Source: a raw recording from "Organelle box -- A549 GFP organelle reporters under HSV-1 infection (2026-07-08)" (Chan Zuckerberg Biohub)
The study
Live A549 human lung adenocarcinoma cells, each well carrying one GFP-tagged organelle marker, were left uninfected or infected with mCherry-tagged herpes simplex virus 1 at MOI 3 and imaged on a spinning-disk confocal. The collection allows organelles to be compared with and without infection. For this marker there are 18 uninfected fields (wells A1, D1) and 32 infected fields (B1, C1).

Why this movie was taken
It is one uninfected control field, not chosen for what it shows. Four panels show the same field. Top left: GFP-SEC61B, an endoplasmic reticulum marker (maximum projection, which may not span the full cell depth). Top right: label-free phase, one plane. Bottom left: the virus's mCherry channel, one plane; no virus was added here. Bottom right: Hoechst (DNA), one plane. There are 7 frames, 3 h apart, at 0 to 18 h after virus was added to the infected wells; no clock is printed. Scale 0.351 µm per pixel. Contrast is fixed, fluorescence is shown at gamma 0.7 and bright parts can saturate. Bleaching, drift and focus are uncorrected. Cells can move, divide or detach unseen between frames. Fields of one well may overlap.

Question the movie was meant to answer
What do the cells, their ER marker and their nuclei do over 18 h without virus, as a baseline for the infected wells?

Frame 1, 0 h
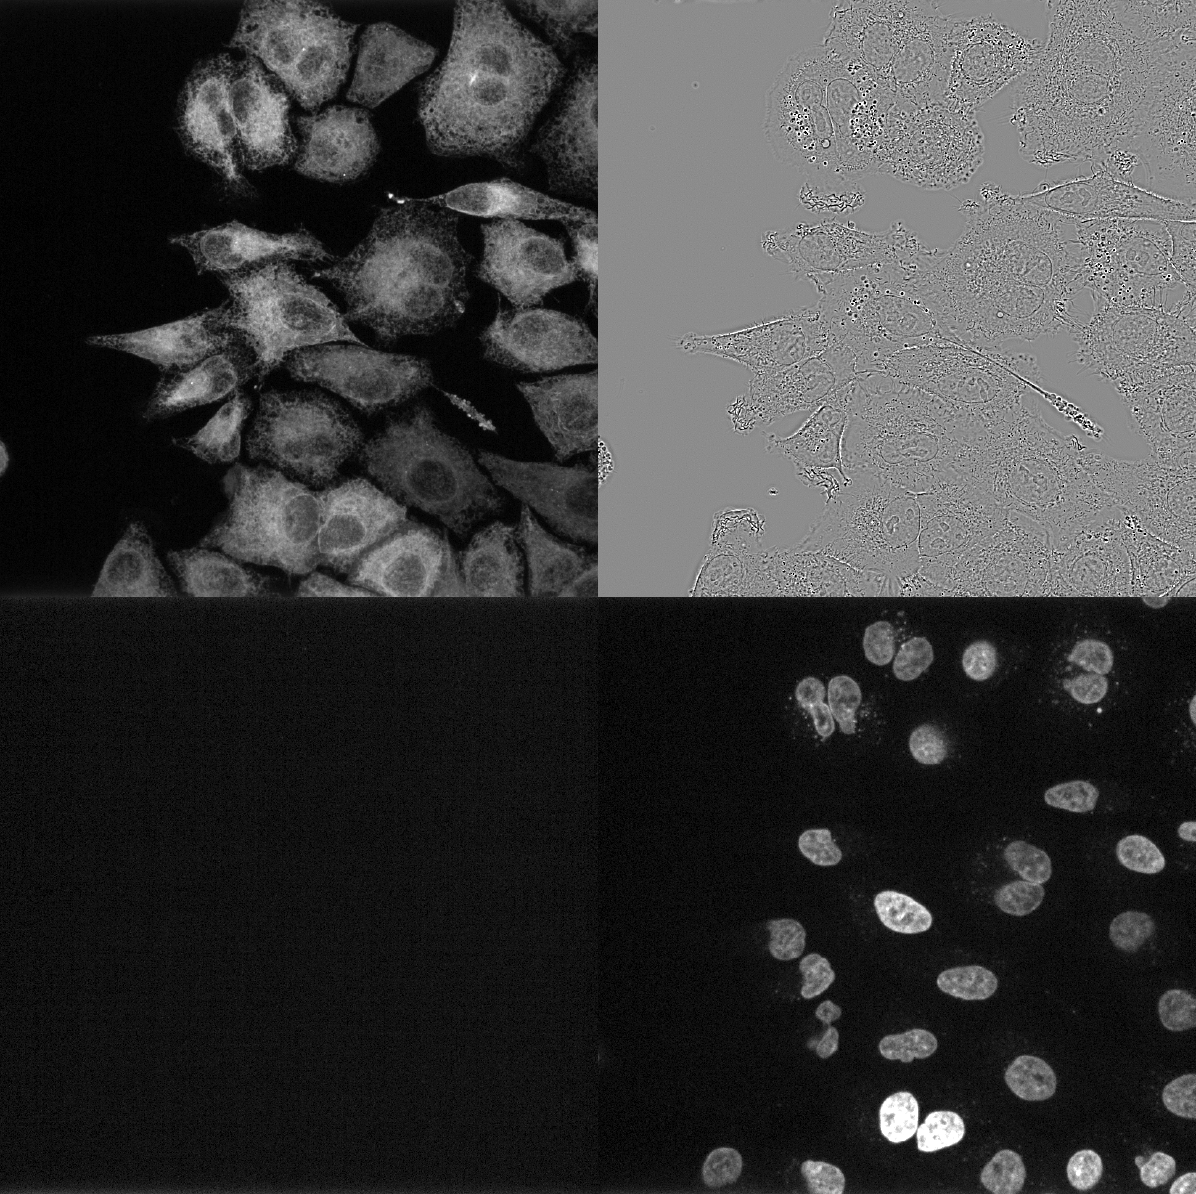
These A549 cells carry GFP-SEC61B, a subunit of the translocon through which newly made secretory and membrane proteins enter the ER. The ER is one continuous membrane system: it wraps the nucleus as the outer nuclear envelope and spreads outward along microtubules as sheets and tubules. HSV-1 replicates in the nucleus, makes its glycoproteins at the ER and exits through the nuclear envelope, so the infected wells ask how this membrane is remodelled. This well shows what the ER and nuclei do without virus.

At the start the cells are attached and spread, forming a loose sheet that borders open substrate. Their ER looks intact, with SEC61B rimming the nuclei, dense around them and thinning to a lacy network at the periphery. Marker level differs between cells, probably from uneven expression and cell thickness. Tapered cells at the free edge, and one long process ending in a granular, SEC61B-containing tip, suggest migration, which a single frame cannot establish.

No cell shows condensed mitotic chromosomes. Several cells appear binucleate, and a few nuclei are lobed or small and irregular, so abnormal nuclei are already part of the baseline. Hoechst puncta surround some of them; their identity is unclear. The mCherry channel is empty, as expected without virus.

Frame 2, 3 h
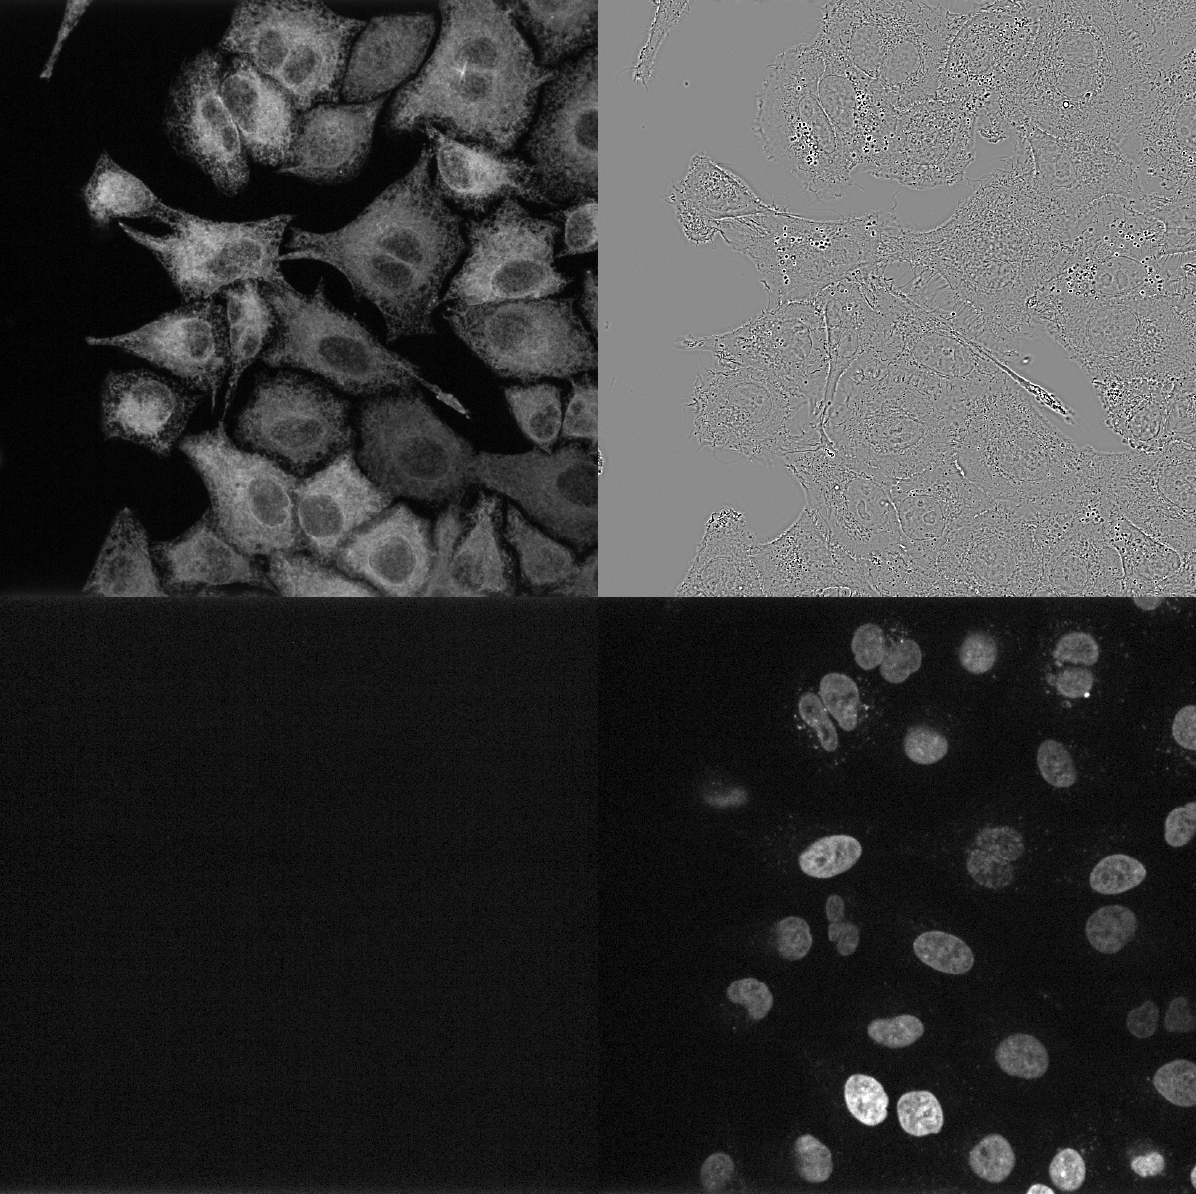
Uninfected cells are crawling and reshaping while their ER stays continuous and travels with them. At the free edge, matching nuclei between frames suggests that several cells moved about 24 to 38 µm while one neighbour's nucleus barely moved, so each cell migrates on its own rather than the sheet shifting. One now sits farthest out, its nucleus blurred in the single Hoechst plane, probably because it is taller. The long process now looks like a trailing tail: its cell body moved away from the tip, the tip followed, and SEC61B runs continuously into it. Actomyosin contraction and adhesion release probably drive this, with microtubules carrying the ER along. The spindle-shaped cell has also lost its thin process and become more compact.

Near the gap, two small neighbouring cells with small, dim nuclei stand where one larger cell was. They are probably daughters of an unseen division, although a cell arriving from outside the field is possible.

The ER still rims nuclei and forms peripheral networks, so motility alone reshapes it without fragmentation. The large central cell remains binucleate, and mCherry remains absent.

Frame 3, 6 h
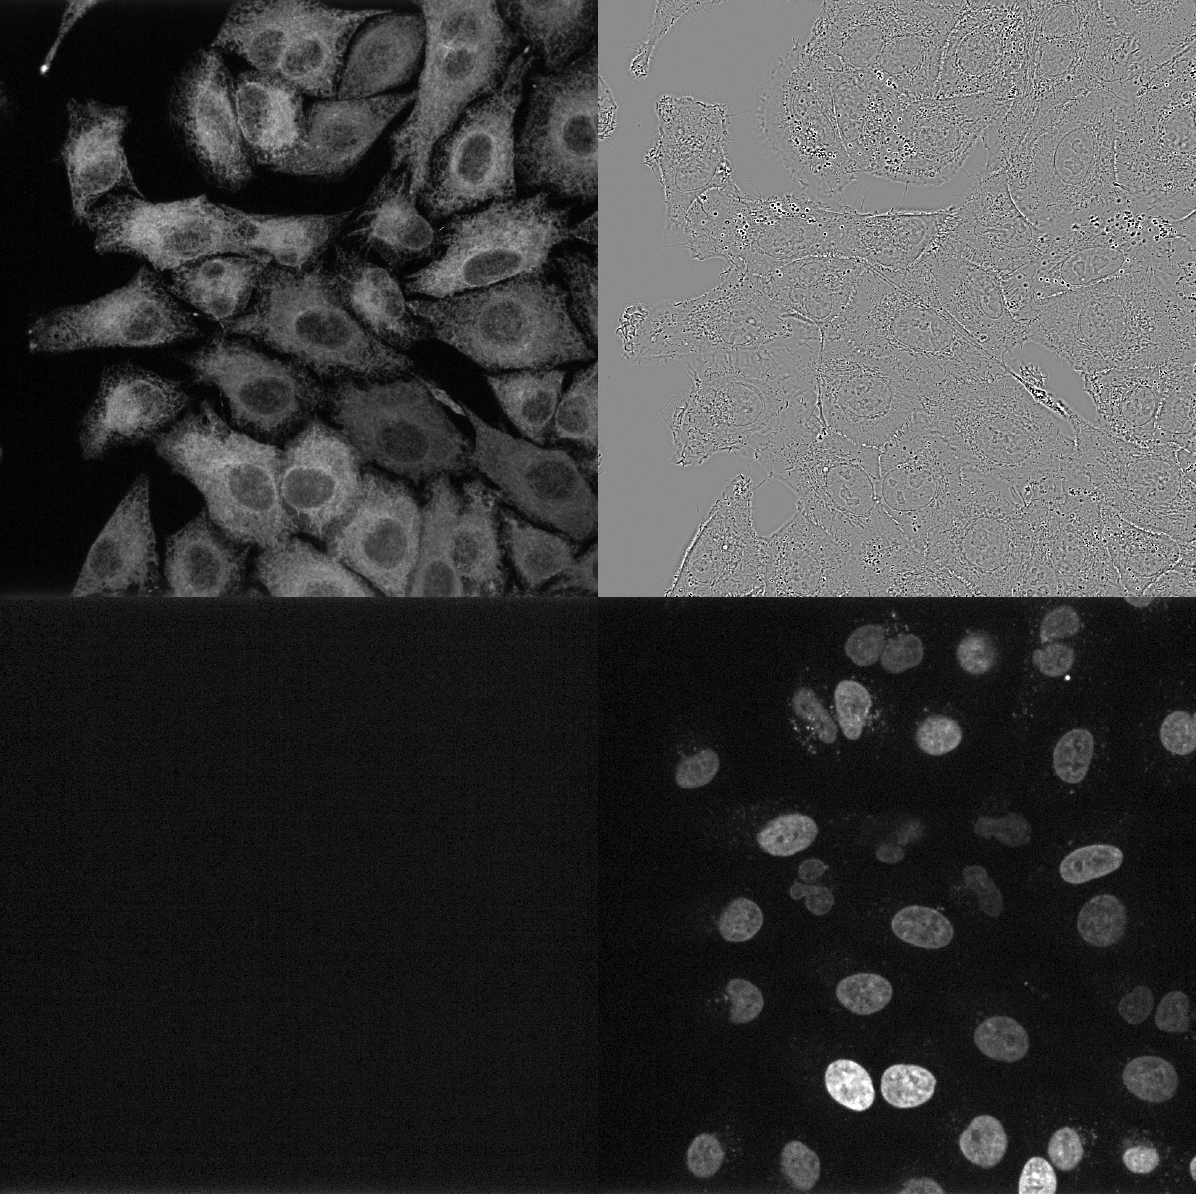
The large central binucleate cell has probably divided into three. In its place stand three smaller cells, each with ER of its own and dim, small or lobed nuclei, while the surrounding cells can all be matched to their 3 h positions. Cells with doubled genomes often carry extra centrosomes, which can build a multipolar spindle and distribute chromosomes unequally; that would explain the misshapen nuclei. Mitosis itself fell between frames, so a two-way division plus an unnoticed arrival remains possible. SEC61B already forms rims and peripheral networks in these cells, so the ER was partitioned and re-spread within 3 h.

Migration continues: a free-edge cell advanced about 17 µm, its narrow point becoming a broad, ruffled front, and the outermost cell's nucleus is now sharp, consistent with flattening. The cell with the trailing tail moved farther from its tip, whose SEC61B link is now hard to follow. mCherry remains absent, so abnormal nuclei and ER redistribution can arise without virus.

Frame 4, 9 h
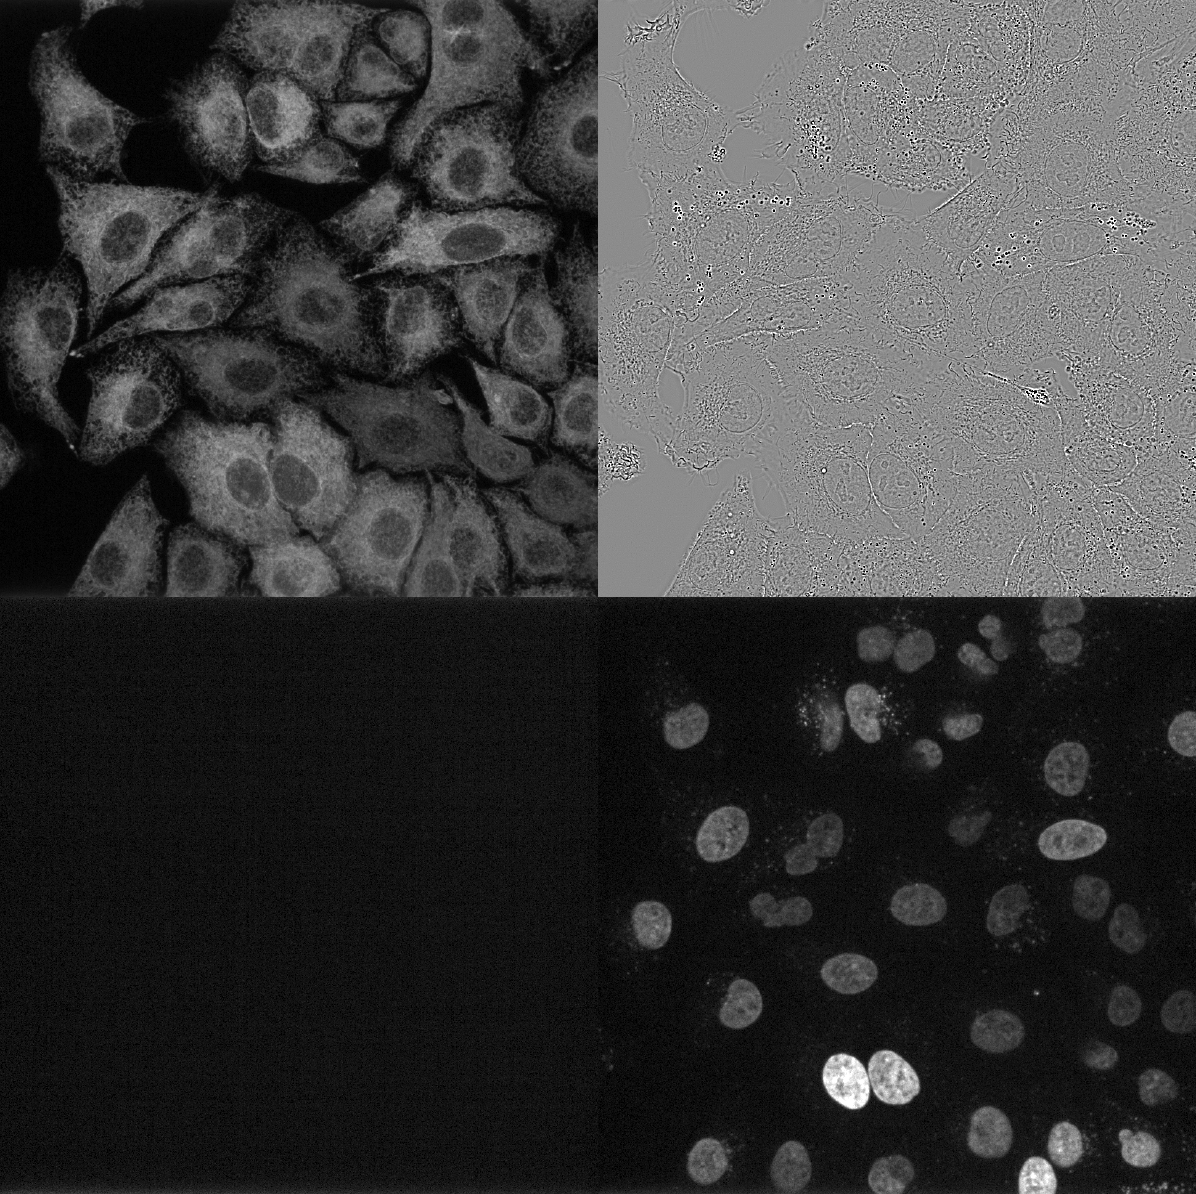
Division becomes the main event: four cells have probably each divided in two since 6 h. Two lie in the upper cluster, where broad cells with one round nucleus gave way to pairs of small cells with small nuclei. One is in the right-hand sheet and one beside the shrinking inner gap. The pairs occupy the parent's footprint, and neighbours can be matched, so arrivals are unlikely. Each daughter already has continuous SEC61B around its nucleus, so ER inheritance and envelope rebuilding finished within 3 h, though no mitotic figure was caught. One upper daughter has a divided or lobed nucleus, suggesting imperfect segregation.

At the free edge, the nuclei of three cells moved about 16 to 31 µm as the cells spread onto open substrate, while a fourth stayed almost in place. Two cells with lobed nuclei appear to follow, stretching tapered, ER-filled processes toward the edge, so abnormal nuclei have not stopped them moving. The granular tip has shortened into a compact, SEC61B-containing body that stays beside the inner gap, still drawn out into a thin fibre in phase. The tail is therefore shrinking but has not been fully withdrawn; whether it is still joined to its cell is unclear. mCherry remains absent, so this proliferation is the uninfected baseline.

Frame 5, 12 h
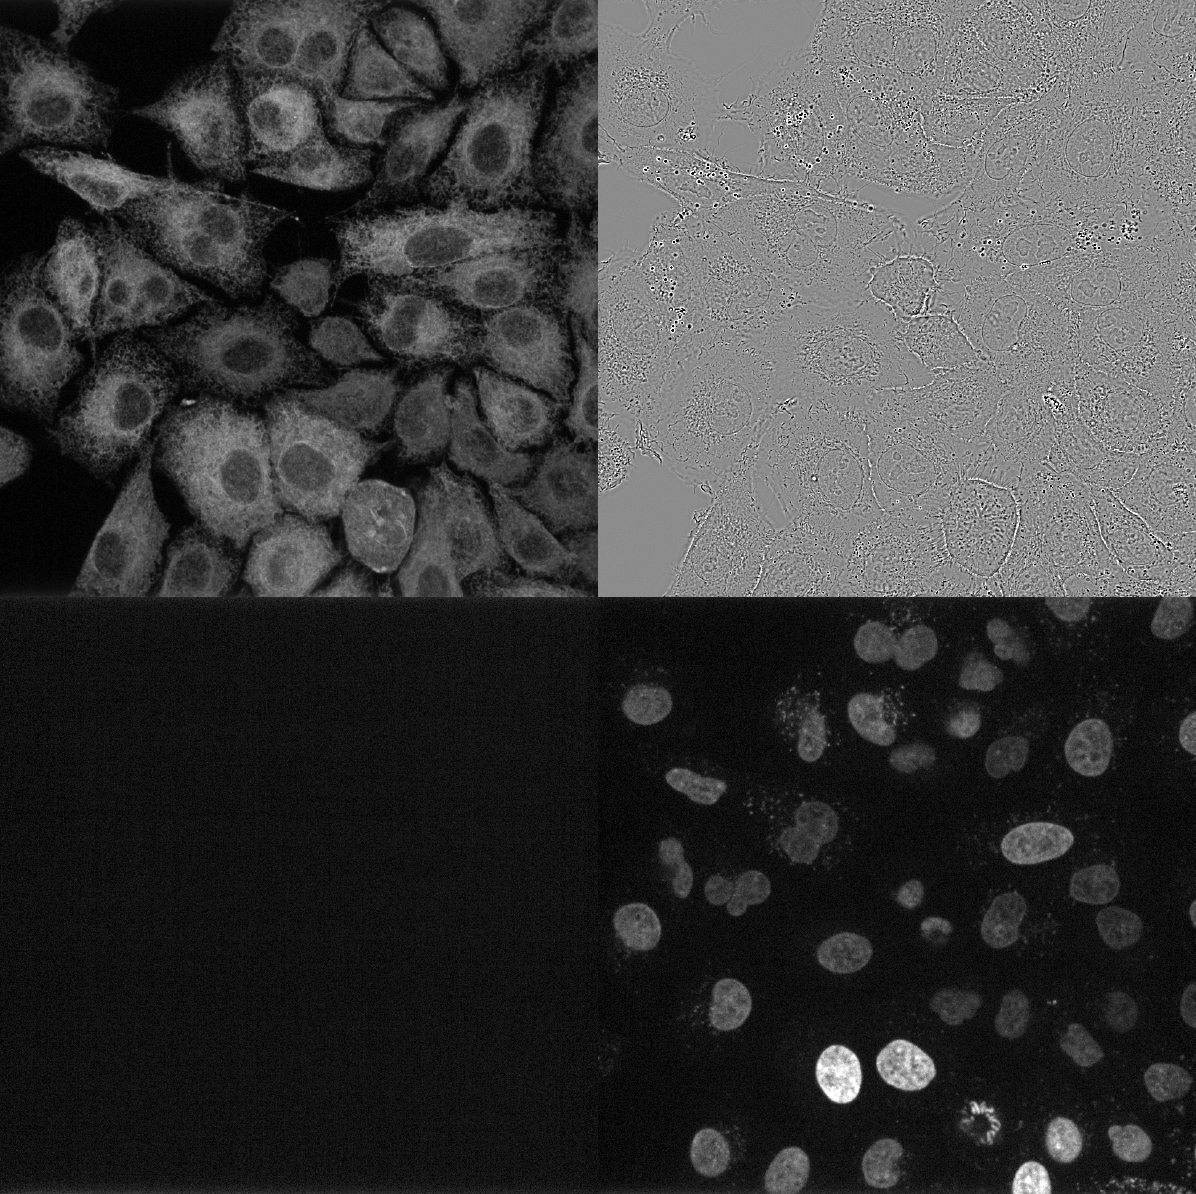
Division continues, and one cell is now caught in mitosis. Beside the pair with intense Hoechst, a cell that had a round nucleus at 9 h has rounded up, and its condensed chromosomes form a ring, as in prometaphase or a metaphase plate viewed along the spindle axis. Its SEC61B has lost the nuclear rim and fills the cell, with bright internal strands. The nuclear envelope has therefore broken down and its membranes have probably merged into the ER, some gathered around the spindle.

Three other cells have probably divided: the central cell, its dim neighbour and a free-edge cell. The central daughters look youngest: their nuclei are small, SEC61B is compact without clear rims or peripheral lace, and their retracted edges expose substrate. Nuclear regrowth and ER spreading therefore continue after the daughters separate. The presumed free-edge daughters have elongated, lobed nuclei and lie about 27 µm apart. mCherry remains absent, so rounding and rim loss can be normal mitosis.

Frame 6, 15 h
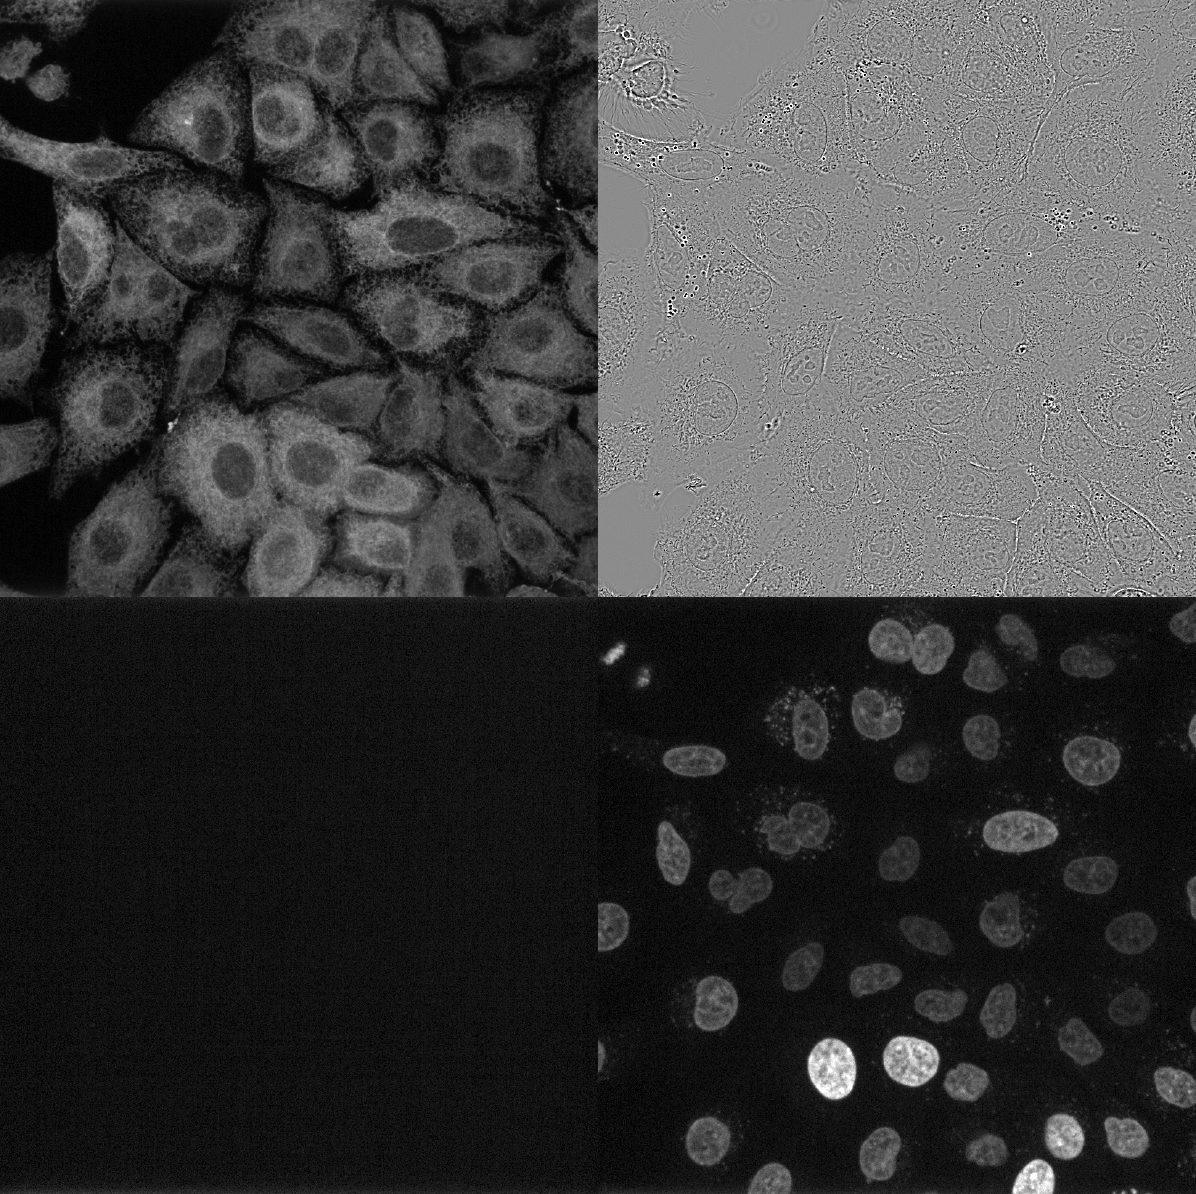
The cells now show successive steps of rebuilding after mitosis. The cell that was mitotic at 12 h has been replaced by two smaller neighbours with decondensed nuclei and SEC61B rims, so chromosome separation, cytokinesis and envelope reassembly all took less than 3 h. The young central daughters have roughly doubled their nuclear area, re-spread a lacy ER and closed the open substrate around them, consistent with renewed nuclear import and microtubule-guided ER extension. The dim central cell beside them has probably divided too, as two elongated cells occupy its place.

At the free edge, the outermost cell, flat and round-nucleated at 12 h, is now probably in telophase: two compact chromatin masses lie about 12 µm apart in its former territory, each in its own small SEC61B-filled body. A migrating leader cell has thus rounded and divided while staying attached. Phase shows fibres radiating from the rounded cell, probably retraction fibres that keep it anchored.

The presumed free-edge daughters' nuclei are now smoother ovals, so their lobing at 12 h was at least partly transient; other cells remain lobed or multinucleate. mCherry remains absent.

